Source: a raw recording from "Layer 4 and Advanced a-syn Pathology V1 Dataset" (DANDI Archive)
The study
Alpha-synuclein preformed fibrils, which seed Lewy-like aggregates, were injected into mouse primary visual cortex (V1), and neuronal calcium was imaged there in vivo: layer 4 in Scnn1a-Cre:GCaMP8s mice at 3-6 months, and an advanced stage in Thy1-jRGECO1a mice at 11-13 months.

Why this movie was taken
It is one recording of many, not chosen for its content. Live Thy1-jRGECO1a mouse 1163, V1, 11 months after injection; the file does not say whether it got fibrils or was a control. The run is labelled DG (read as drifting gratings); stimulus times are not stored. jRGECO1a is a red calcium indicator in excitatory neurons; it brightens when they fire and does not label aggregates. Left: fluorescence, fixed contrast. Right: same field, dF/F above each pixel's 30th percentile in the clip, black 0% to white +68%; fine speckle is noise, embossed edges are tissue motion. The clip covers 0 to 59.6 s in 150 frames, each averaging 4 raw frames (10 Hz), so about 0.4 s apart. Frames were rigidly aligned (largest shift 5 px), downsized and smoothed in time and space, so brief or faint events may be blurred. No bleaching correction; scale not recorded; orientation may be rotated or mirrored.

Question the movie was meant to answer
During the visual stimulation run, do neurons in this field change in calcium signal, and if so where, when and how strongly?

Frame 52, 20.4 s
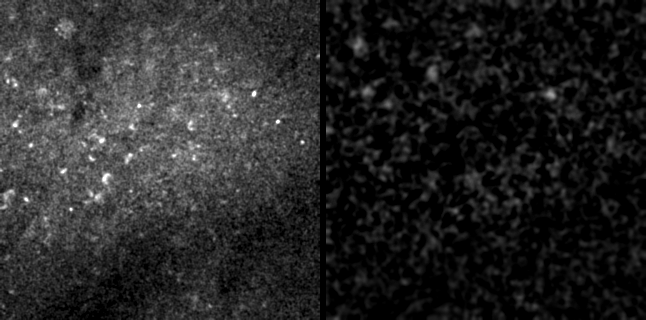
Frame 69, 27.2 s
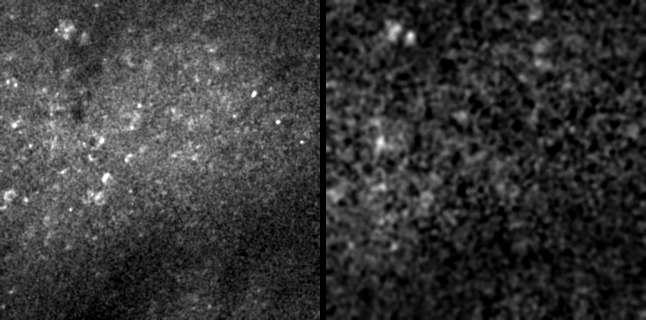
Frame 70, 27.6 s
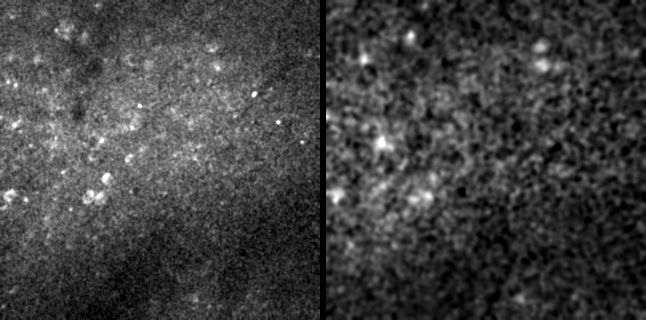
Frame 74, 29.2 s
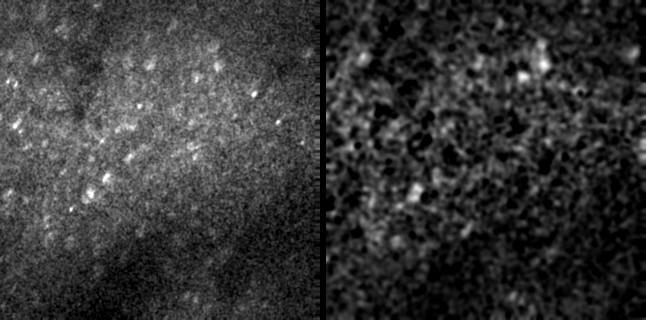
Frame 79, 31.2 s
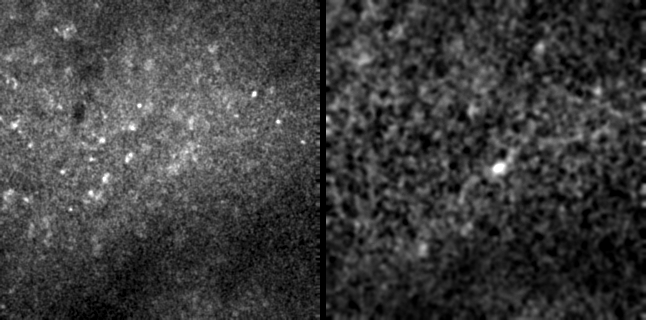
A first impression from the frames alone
Deep field-wide dips follow only some neuropil peaks and are separated by whole four-second cycles. dF/F nearly vanishes at 16.8-17.2, 36.8 and 44.8 s, about 9-10% below the usual level and about 1.2 s after a peak. The intervals (about 20 and 8 s) are multiples of the four-second rhythm, yet most cycles have no comparable dip. Puncta stay sharp, so focus is an unlikely cause. Possible causes are suppression after particular stimuli, an arousal drop, a cortical down-state-like pause, or a transient fall in collected light from blood volume. Why only certain cycles dip is unexplained.

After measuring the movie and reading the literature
Visual cortex glow briefly dips in some cycles
In a mouse apparently viewing gratings, the glow of the whole imaged patch of visual cortex drops by about 10% for a second or so, deeply in 3 of about 15 four-second cycles, and the data fit a real fall in nerve-fibre activity better than a lighting or focus fault.

Untested first: stimulus times, running, pupil and an activity-independent label are not stored, so cause and mechanism cannot be settled, nor can any link to synuclein.

The dips are there. In 3 of about 15 cycles mean fluorescence falls 9-11% below its usual level, at 17.0, 36.8 and 44.8 s, shortly after a small peak, in all 36 blocks of the field.

They sit on a stimulus-like rhythm. Neuropil follows a 4-s cycle in 5 of 5 grating movies (4 mice), and 21 of 25 deepest minima fall near its trough, against 1 of 5 in the only spontaneous movie. Equally deep dips appear in only one other movie, mouse 1166. The spontaneous movie also has field-wide dips of 6-7%, so the phase locking, more than dipping as such, goes with gratings.

Is it light or calcium? A screen leak would change dark and bright tissue by equal counts; the fall scales with brightness. A gain or uniform absorption change would dim bright puncta too. Small puncta, net of surround, stay within about 4% in 5 of 5 grating movies while their surrounds fall 6-14%, and in the main movie the all-puncta slope is 0.15 against 0.95 for an injected gain change. They are probably lysosomal indicator, known in this line. Focus gives the reverse pattern: at 32.8 s puncta dim and tissue does not.

Some measurements go the other way. Large puncta fall by 2-12%, all-puncta slopes in three other movies are 0.43-0.56, and the brightest 20 cannot exclude gain in the main movie or in 1166. Soma-like objects sharing the calcium fall would explain this, but I split by size after seeing it. Haemodynamic dimming, shown for GFP during gratings, is the strongest rival and may contribute.

Best reading, about 65%: a short fall of neuropil calcium after the visual response. The idea that only certain cycles dip is partly one of degree. Drops range continuously from 2 to 14% and trough level follows a slow baseline (Spearman 0.71). Removing the deepest cycles leaves the rhythm, though that cut is chosen on the outcome. Why some cycles go deep is open; no repeat at a fixed lag was clear.

The nearest opened paper, PMC11002944, already reports visual calcium depression in excitatory cells of mouse visual cortex. What I did not find in print is brief, cycle-locked, field-wide dips of uneven depth. The record has no results and its paper was not found.

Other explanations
Haemodynamic light loss: about 15%. Gratings lower GFP signal in V1 under two-photon (PMC12119086). Against: small puncta spared in 5 of 5 DG movies, speed. A dark vessel-like spot gave no field correlation (|r|<=0.09), but its diameter was not measured. It may contribute.
Arousal or slow-state fall alone: about 10%. Explains the slow baseline and the spontaneous dips, not the 4-s locking.
Uniform laser, detector or gain change: under 5%. Small puncta spared; locking absent in the spontaneous movie. Bright-20 set inconclusive.
Additive screen light leak: under 5%. It would leave net puncta unchanged, as seen, but needs equal counts in dark and bright tissue; the fall runs from about 6 to 23 counts.
Focus or motion: under 5%. Residual shift at most 0.4 px. At 32.8 s, probably a focus shift, puncta fall 13% with background unchanged, the opposite pattern.
Stimulus identity as the reason only some cycles dip: cannot tell. Best repeat 0.28 at lag 5 cycles, with many lags tried.

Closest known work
Nearest: PMC11002944 (passages read). Thy1-GCaMP6s mouse visual cortex; visual stimulation gives balanced calcium activation and depression below pre-stimulus level, with soma and neuropil measured. Same: stimulus-related calcium depression in excitatory cells. Differs: 10-s stimuli, depression over many seconds, focus on electrical stimulation. Left as new: brief, field-wide dips locked to a 4-s cycle and deep in only some cycles, in Thy1-jRGECO1a.
PMC5519560 (passages read): grating-driven V1 neuropil is coherent over at least 200 um and depends on brain state; no undershoot in the passages read.
PMC12119086 (read in part): grating-evoked GFP decrease; haemodynamic origin, the main rival.
PMC6181368 (passages read): Thy1-jRGECO1a half-decay 110-180 ms, lysosomal accumulation; used as control knowledge.
PMC8643497 (passages read): fibril-seeded cortical dysfunction; no neuropil dips in the passages read.
PMC4537103 (passages read): late excitatory rebound after a flash; not a dip.
PMC5444901 (not opened): inhibition and down states; lead only.

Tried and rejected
Cycle-lag repeats for stimulus identity: none clear. Local-event count for somatic silence: too sparse (median active area 0.04%). Dip-by-dip puncta in one movie: too noisy, so slopes with injected gain and pooled dips in six movies were used. Vessel spot: no relation, a weak test because its diameter was not resolved.
Could processing make it? 4-frame averaging and 1-2-1 smoothing blur dips but cannot create 10% whole-field falls or a 4-s rhythm. The right panel clips at each pixel's 30th percentile, so a 10% fall looks like near-blackness; all numbers come from the left panel with gamma inverted. Three DG clips share trough phase 0.8 s in clip time, but raw-time phases are 0.0, 1.4 and 1.9 s; a 10-frame codec cycle is unlikely because the spontaneous clip lacks it. A 60-s excerpt (15 cycles) of a 150-s run limits counts. Polynomial detrending was used for folds only.

